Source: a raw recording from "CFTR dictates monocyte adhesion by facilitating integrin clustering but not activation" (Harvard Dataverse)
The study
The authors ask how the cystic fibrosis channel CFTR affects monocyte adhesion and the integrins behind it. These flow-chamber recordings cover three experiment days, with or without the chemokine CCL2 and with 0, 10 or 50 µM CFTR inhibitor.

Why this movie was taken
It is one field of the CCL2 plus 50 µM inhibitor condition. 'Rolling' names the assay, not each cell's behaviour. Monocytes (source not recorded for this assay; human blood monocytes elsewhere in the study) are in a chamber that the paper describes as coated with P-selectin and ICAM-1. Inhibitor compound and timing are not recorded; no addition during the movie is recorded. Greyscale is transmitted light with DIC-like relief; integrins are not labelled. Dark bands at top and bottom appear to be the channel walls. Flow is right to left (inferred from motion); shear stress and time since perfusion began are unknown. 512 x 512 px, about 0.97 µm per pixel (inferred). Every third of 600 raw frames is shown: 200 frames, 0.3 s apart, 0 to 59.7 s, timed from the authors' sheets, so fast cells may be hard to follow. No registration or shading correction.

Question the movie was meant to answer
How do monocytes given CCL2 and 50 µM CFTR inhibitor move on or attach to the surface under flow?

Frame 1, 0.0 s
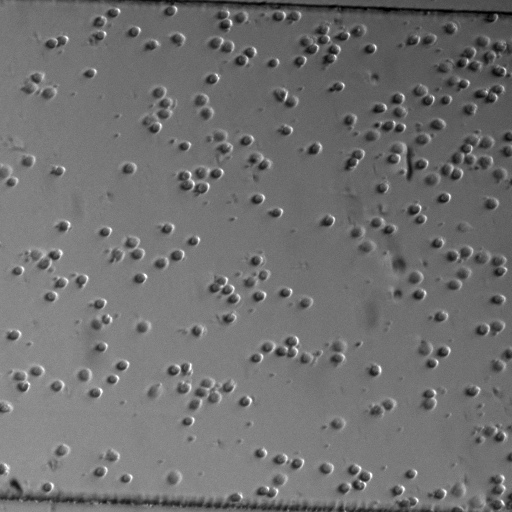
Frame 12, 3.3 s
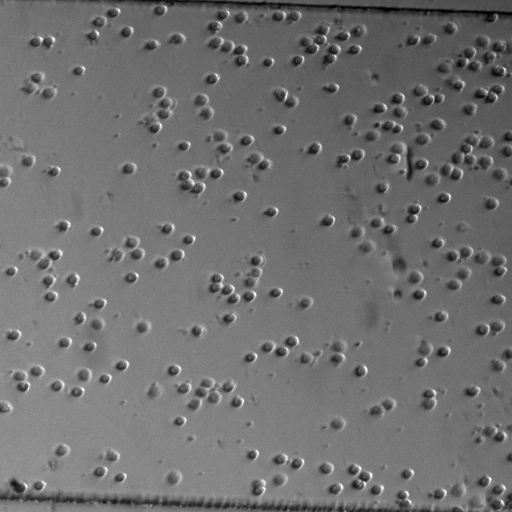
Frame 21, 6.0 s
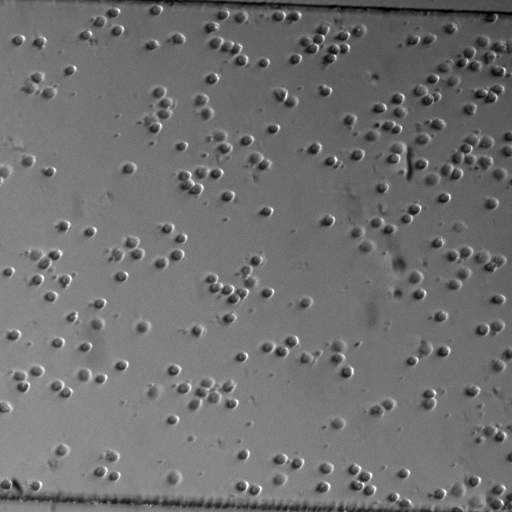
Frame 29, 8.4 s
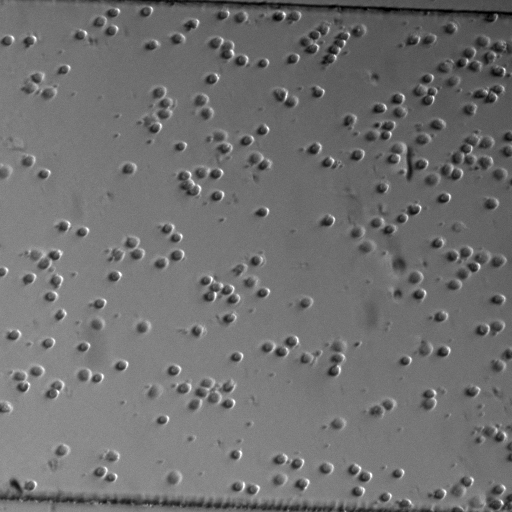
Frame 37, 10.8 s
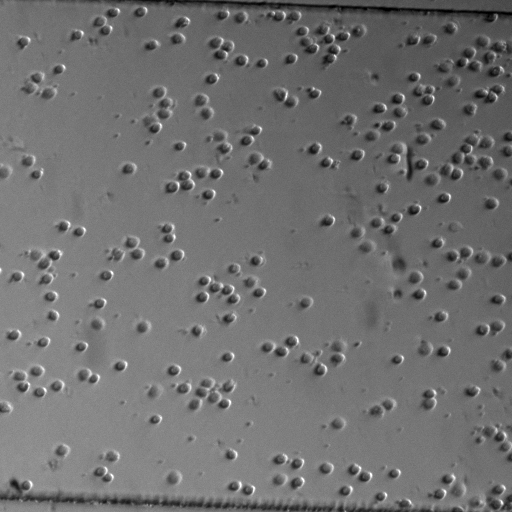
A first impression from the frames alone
Each roller keeps its own speed for tens of seconds, even across a burst. Estimated from the close-up sheets, the small sharp cell averages about 1.8 µm/s before its burst (0-10.2 s) and about 1.8 µm/s after it (15.3-25.5 s). A second averages about 2.2 µm/s before (0-13.5 s) and 2.0 µm/s after (18.3-37.5 s). A third stays at about 1.8-2.1 µm/s in four successive blocks from 13.5 to 59.7 s. If a burst replaced the bond set at random, or if local ligand set the speed, speeds should reset after tens of micrometres of new floor. Probably speed is set by something the cell carries, such as PSGL-1 number or arrangement, size, or microvilli. One roller that burst near 52 s moved faster and irregularly afterwards, so the rule is not universal. The notes gave only short-interval speeds.

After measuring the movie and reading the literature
Many rolling monocytes keep their own pace
Most monocytes rolling along the chamber floor (30 of 40 here) went about as fast in the second half of their track as in the first; breaking loose and jumping ahead blurs that pace but usually does not erase it, and in three of four movies where it could be tested well the pace followed the cell rather than the patch of floor.

First, what could not be tested or came out against. Nothing in these movies labels PSGL-1, so the cause is open. In this movie, speed just before and after a burst is barely related (18 cells, rho 0.16, not significant), against 0.75 where no burst intervenes; skipping the last 3 s before the burst gives 0.43 (17 cells, p=0.04), in an analysis chosen afterwards. Only 12 of 35 rollers stay near their own mean in every ten-second block. One of five other movies, a crowded field of the same condition, does not repeat the result once slow cells are left out (rho 0.01, 116 cells).

What is seen is still substantial. The reader's three cells are measured correctly: 1.71 then 1.80 µm/s, 2.19 then 2.40, and 1.6-2.2 throughout. The overtaking is real. In this movie 30 of 40 rollers go about as fast in the second half of their track as in the first, and 34 of 40 are closer to their own earlier speed than to a typical other roller's; the correlation of 0.72 is unchanged after allowing for lane and position. Ten-second blocks agree: 63% of the variance in log speed lies between cells. Four of five other movies repeat this, including untreated cells, CCL2 alone and the lower inhibitor dose (one movie each), and the same four show carry-over across bursts (0.49-0.79, one with only 8 cells). A burst blurs a cell's pace; usually it does not erase it.

Does the floor set the pace? When two cells crossed the same small patch at different times, their speeds were unrelated in three well-powered movies (38-303 cell pairs), while each cell's speed elsewhere did predict its speed there. A synthetic floor pattern was detected by the same test. This movie has only 11 such pairs and cannot exclude the floor alone, and the crowded field shows neither influence clearly. The best inference is that a property of the cell sets much of its pace. Size may matter in two movies of six. A state lasting about a minute is not excluded.

That rolling leukocytes differ individually is accepted (PMC1839892), and mean speed has been tied to PSGL-1 across patients (PMC4933935). What seems left is the separation of cell from floor and the behaviour across bursts. The source paper could not be opened and the search covered open papers only. Every third raw frame was used; that suffices for steady rolling but not for details of the jumps. Next: track the raw frames and stain PSGL-1 on the same cells.

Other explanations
1. Local floor ligand as the main cause: excluded at about 0.2 log units in other2, other5, other8 for patterns about 8 px in scale; not excluded in this movie, other4 or other7. About 7%.
2. Shear lane or position: lane-adjusted half-to-half rho stays 0.47-0.91 in all six. Against my reading of a uniform field, cell speed does vary with distance from mid-channel in three movies (0.32, -0.29, 0.31) and with time in other7 (0.39). About 3% as main cause.
3. A temporary state (bond or tether number, ongoing activation) lasting tens of seconds and partly lost at bursts. For: weaker correlation across bursts here, drop to 0.29 at 50 s here, lag correlation falling in other7. Against: flat curve in other2. About 15%; beyond 60 s it cannot be told from a trait.
4. Size: larger cells faster here (rho 0.52) and in other2 (0.32), but -0.05 to 0.05 in the other four. It may contribute in this movie; not a general cause.
5. Contrast correlates with speed (0.13-0.48); slow cells left in the background could cause this, or a focus/height or cell-type difference. Unresolved. Contaminating cell types or bound platelets are possible and would be cell-borne.

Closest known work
Nearest opened: PMC1839892, which states that individual leukocytes in flow chambers behave differently under identical conditions ('No two cells behave the same') and roll in jerky stop-and-go. Same: between-cell heterogeneity. Left as new: separating cell from floor, and following speed through a burst (not seen in the passages read).
PMC4933935 (opened): single-neutrophil speed distributions on E-selectin; speed correlates with PSGL-1 expression across patients. Differs: between donors, no persistence test.
PMC3110418 (opened): HL60 on P-selectin patterns; poses telling single cells apart by rolling characteristics as future work.
PMC4474963 (opened): simulations varying PSGL-1 number; cites Chang and Hammer on receptor heterogeneity. Speaks somewhat against PSGL-1 number as the cause: tether rolling distance did not change with it.
PMC5663538 (opened): persistence of adhesion, not of individual speed.
PMC8280113 and PMC9719218 (opened): nothing on this in the passages read.
PMC4928115 (abstract only): breaking a tether causes a forward microjump.
From memory, not opened: Goetz and colleagues 1994 on velocity variance of individual rolling neutrophils, possibly the nearest precedent.

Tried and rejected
Lane, position and region as the cause. Size as a general cause. Very slow cells as the sole source of the correlation: rejected in five movies, accepted in other4. Misidentification at the overtaking. Hang-up before a burst explains part of the weak burst memory at most, as windows also changed between checks. An earlier pooled z over six movies is dropped: it hid other4's failure and this movie's weakness.

Excerpting: only every third raw frame was used, with a single focal plane and no projection. A steady roller moves about 0.6-1 px per frame, so average speed is safe; very fast jumps may be missed or linked to the wrong cell. Overlapping cells in crowded fields were not all checked by eye. Swaps should mostly weaken persistence, but gap joining prefers a steady forward continuation, which could favour it slightly.

